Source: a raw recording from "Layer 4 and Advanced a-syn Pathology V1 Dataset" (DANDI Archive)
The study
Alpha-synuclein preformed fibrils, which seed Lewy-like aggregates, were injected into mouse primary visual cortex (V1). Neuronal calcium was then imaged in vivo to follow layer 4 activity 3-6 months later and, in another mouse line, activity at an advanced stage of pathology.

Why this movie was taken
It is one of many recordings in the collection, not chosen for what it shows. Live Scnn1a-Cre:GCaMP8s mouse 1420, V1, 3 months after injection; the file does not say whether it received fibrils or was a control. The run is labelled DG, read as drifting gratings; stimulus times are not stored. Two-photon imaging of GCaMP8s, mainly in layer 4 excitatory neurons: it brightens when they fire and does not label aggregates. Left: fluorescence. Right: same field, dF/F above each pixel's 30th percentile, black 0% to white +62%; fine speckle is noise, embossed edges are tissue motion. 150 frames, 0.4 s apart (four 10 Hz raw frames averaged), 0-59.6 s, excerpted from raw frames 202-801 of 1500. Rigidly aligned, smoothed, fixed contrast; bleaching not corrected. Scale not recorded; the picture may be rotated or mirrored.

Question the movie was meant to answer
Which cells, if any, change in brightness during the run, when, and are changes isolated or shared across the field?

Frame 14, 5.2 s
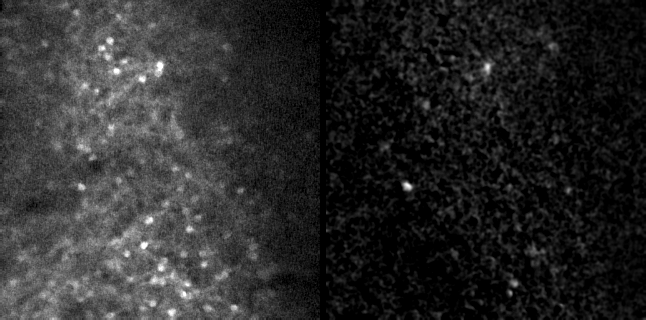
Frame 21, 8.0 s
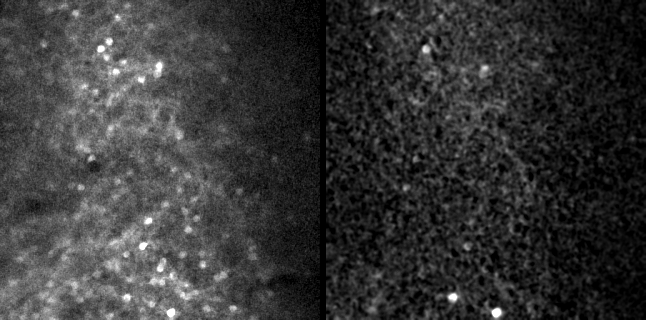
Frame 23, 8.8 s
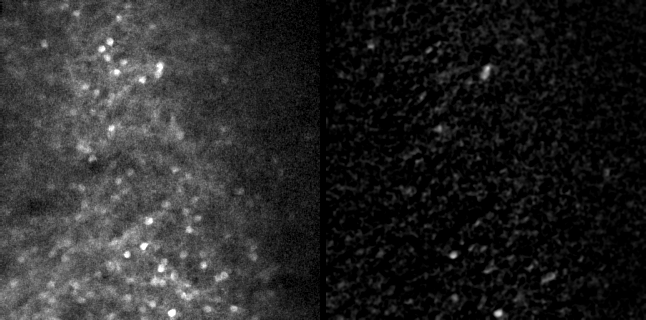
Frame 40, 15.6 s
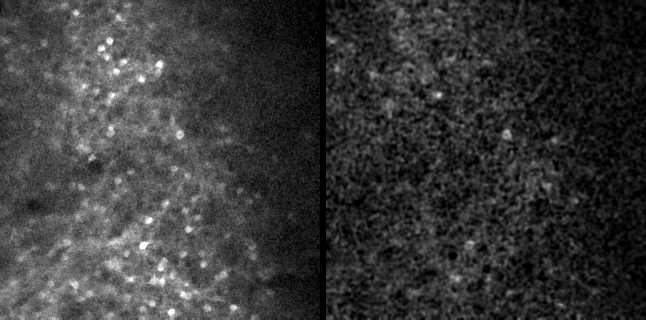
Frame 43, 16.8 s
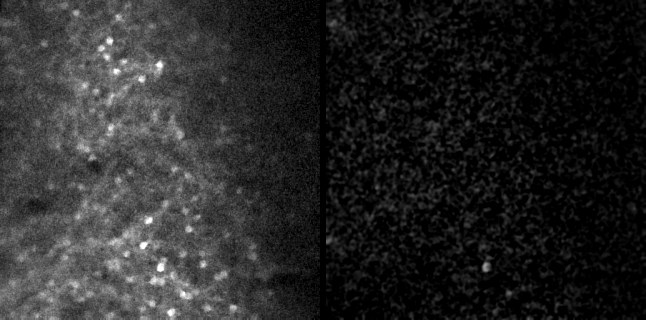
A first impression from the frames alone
One neuron fires repeatedly, each time just after the usual time of the shared rise. Seen: signals at the same position at 4.8 s (weak), 8.4-8.8, 20.4, 40.4-40.8 and 52.4 s; the notes do not link the first and last to this cell. Reduced by the suggested 4 s period, all fall at about 0.4-0.8 s, after most neuropil peaks. Two events (8.4 and 20.4 s) are each followed by another about 32 s later. Inference: the cell could be tuned to one grating, or respond late or at stimulus offset. Other work shows such late and OFF responses in V1. Five events and a period chosen afterwards leave room for coincidence.

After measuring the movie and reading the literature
One neuron keeps a four-second beat
In one mouse's visual cortex, a single neuron brightened at the same point of a four-second rhythm in all fifteen cycles of a one-minute movie, while the surrounding glow was falling, most likely because it answers a repeating visual stimulus whose timing was not stored.

Two things cannot be tested and limit everything below: stimulus times are not stored, and 900 of 1500 raw frames are unseen. The claim covers one cell in one movie.

The first reader saw one neuron flash five times at the same point of a guessed 4 s rhythm and worried about coincidence. The flashes come from one cell body, though the one at 4.8 s is weak. Coincidence can be dropped. A period picked in one half of the clip holds in the other, and it stays at 4.00 s with all five flashes cut out. The cell peaks within 0.4-1.2 s in 15 of 15 cycles, or 13 of 15 without neuropil correction. In the ten cycles with no listed flash it does so ten times; in the reader's narrower window, six of ten. A sixth event at 57 s was missed.

The rhythm probably belongs to the experiment (about 92%). Cells lock to 4 s clearly in three of five grating runs including this one, weakly in one, not in one, and not in the single spontaneous run. Counted from each recording's start, the neuropil of the four locking runs agrees in phase (p=0.010, or 0.013 with the non-locking run). I infer a 4 s visual programme starting with the recording. One grating run without it is unexplained.

The cell peaks about 1 s after the neuropil, as the neuropil is falling. About nine other regions are early-cycle under light correction, but some are less clearly late in raw traces; a larger antiphase group was partly made by strong subtraction. In mouse 1965 very few cells share this phase.

Whether it answers the end or the start of a grating is open. It rises near a 4 s boundary of the raw clock; grey first would make it an offset cell, grating first an onset cell. I put offset at 50-55%. Its size does not grow with the preceding neuropil (r=-0.52, p=0.06).

Response size varies between cycles and resembles that 32 s earlier (r=0.73, p=0.05, seven pairs). Other modulated regions here agree, but a broader test was near zero and other movies did not favour 32 s. Tuning is about even odds.

Averaging to 0.4 s limits timing and could in principle alias a faster rhythm, but events last several samples and single out one soma.

Onset and offset cells in mouse V1 are published (PMC9072422), as are grating-driven Scnn1a layer 4 cells (PMC6971207). The record does not say whether this mouse had fibrils, so no link to pathology follows. What remains is practical: the missing stimulus clock can be partly recovered from the pixels.

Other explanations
1. Coincidence or a period chosen afterwards. Tested against held-out cycles and halves. Under 1%.
2. Neuropil over-subtraction. For this cell refuted: bump present without subtraction, raw phase 0.85 s and phase-lock p<0.001. For the other "late" cells partly true: of 15, 3 move to the neuropil phase in raw traces and about 9 keep 0.4-1.0 s with p about 0.03 or less at half-weight subtraction; fully raw, several of these 9 sit at 0.06-0.45 s, so they are less clearly late.
3. Several neighbouring cells. One repeated centroid; about 2%, highest for 4.8 s.
4. Motion or focus change. Lateral motion tested, no fit; axial motion not testable, about 2%.
5. Screen light leak. A leak would not pick one soma, and the field signal scales with brightness here; under 1% for the cell. In 1998 and 1965 the field signal has a larger amplitude in the dimmest pixels, so a partial leak there is not excluded and could feed their neuropil phase.
6. Intrinsic, arousal or breathing rhythm. Absent in the spontaneous movie, phases agree across recordings; about 5%.
7. Plain onset response with late neuropil, 35%; undecidable without stimulus times.
8. Alpha-synuclein effect: cannot tell, injection status unknown.
RAW-DATA PROCESSING. Averaging four 10 Hz frames gives 0.4 s samples, and a rhythm near 2.25 or 2.75 Hz could alias to 4 s. Unlikely: large events last several samples with a fast rise and slower fall, and one soma is singled out; not excluded directly because raw frames are unavailable. Averaging limits timing to about 0.4 s. The 30th-percentile baseline and excerpting cannot create a 4 s lock; they do hide 900 frames. Single plane, no projection.

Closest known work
NEAREST: PMC9072422 (opened, passages). Mouse V1 two-photon; cells prefer light onset (ON) or offset (OFF), in clusters; about 25% of data from layer 4. Same: separate onset and offset cells in mouse V1. Differs: receptive-field mapping, not grating trials; like-phase cells here are not clustered (p 0.17-0.50). Left as new: nothing general, only this one cell's timing in an unannotated recording and the partly recovered 4 s clock.
PMC6971207 (opened, passages): Scnn1a-Cre layer 4 imaging, eight grating directions, 3 s grating and 5 s grey, pseudo-random. Same cell class and stimulus kind; one-photon, other timing, no offset cells in passages read.
PMC7092962 (opened, passages): V1 responsiveness and selectivity by depth including layer 4; passages read do not treat offset.
PMC4537103 (opened, passages): late V1 activity after brief grating flashes, mentions the well-known OFF response; layer 2/3, short flashes.
PMC8643497 (opened, passages): cortical activity after striatal alpha-synuclein seeding; no V1 grating test in passages read.
PMC8655498 and PMC11039481, opened by passages: V1 grating responses, no matching offset cell seen.

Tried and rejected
Same-cell check in the other mouse 1420 movies: fields do not match.
Spatial clustering of like-phase cells: none.
32 s repeat: near zero in the whole-trace test here; other movies favour 24 s or nothing.
Clean 15-cell antiphase group: cut to about 9 at half-weight subtraction, fewer in raw traces.
Reader's exact 0.4-0.8 s window: only 6 of 10 unlisted cycles.
Larger cell response after larger neuropil, expected if both follow one grating: not found, r=-0.52, p=0.06.
Motion, focus and light leak: tested.
Not runnable: stimulus alignment, 900 unseen raw frames, injection status.

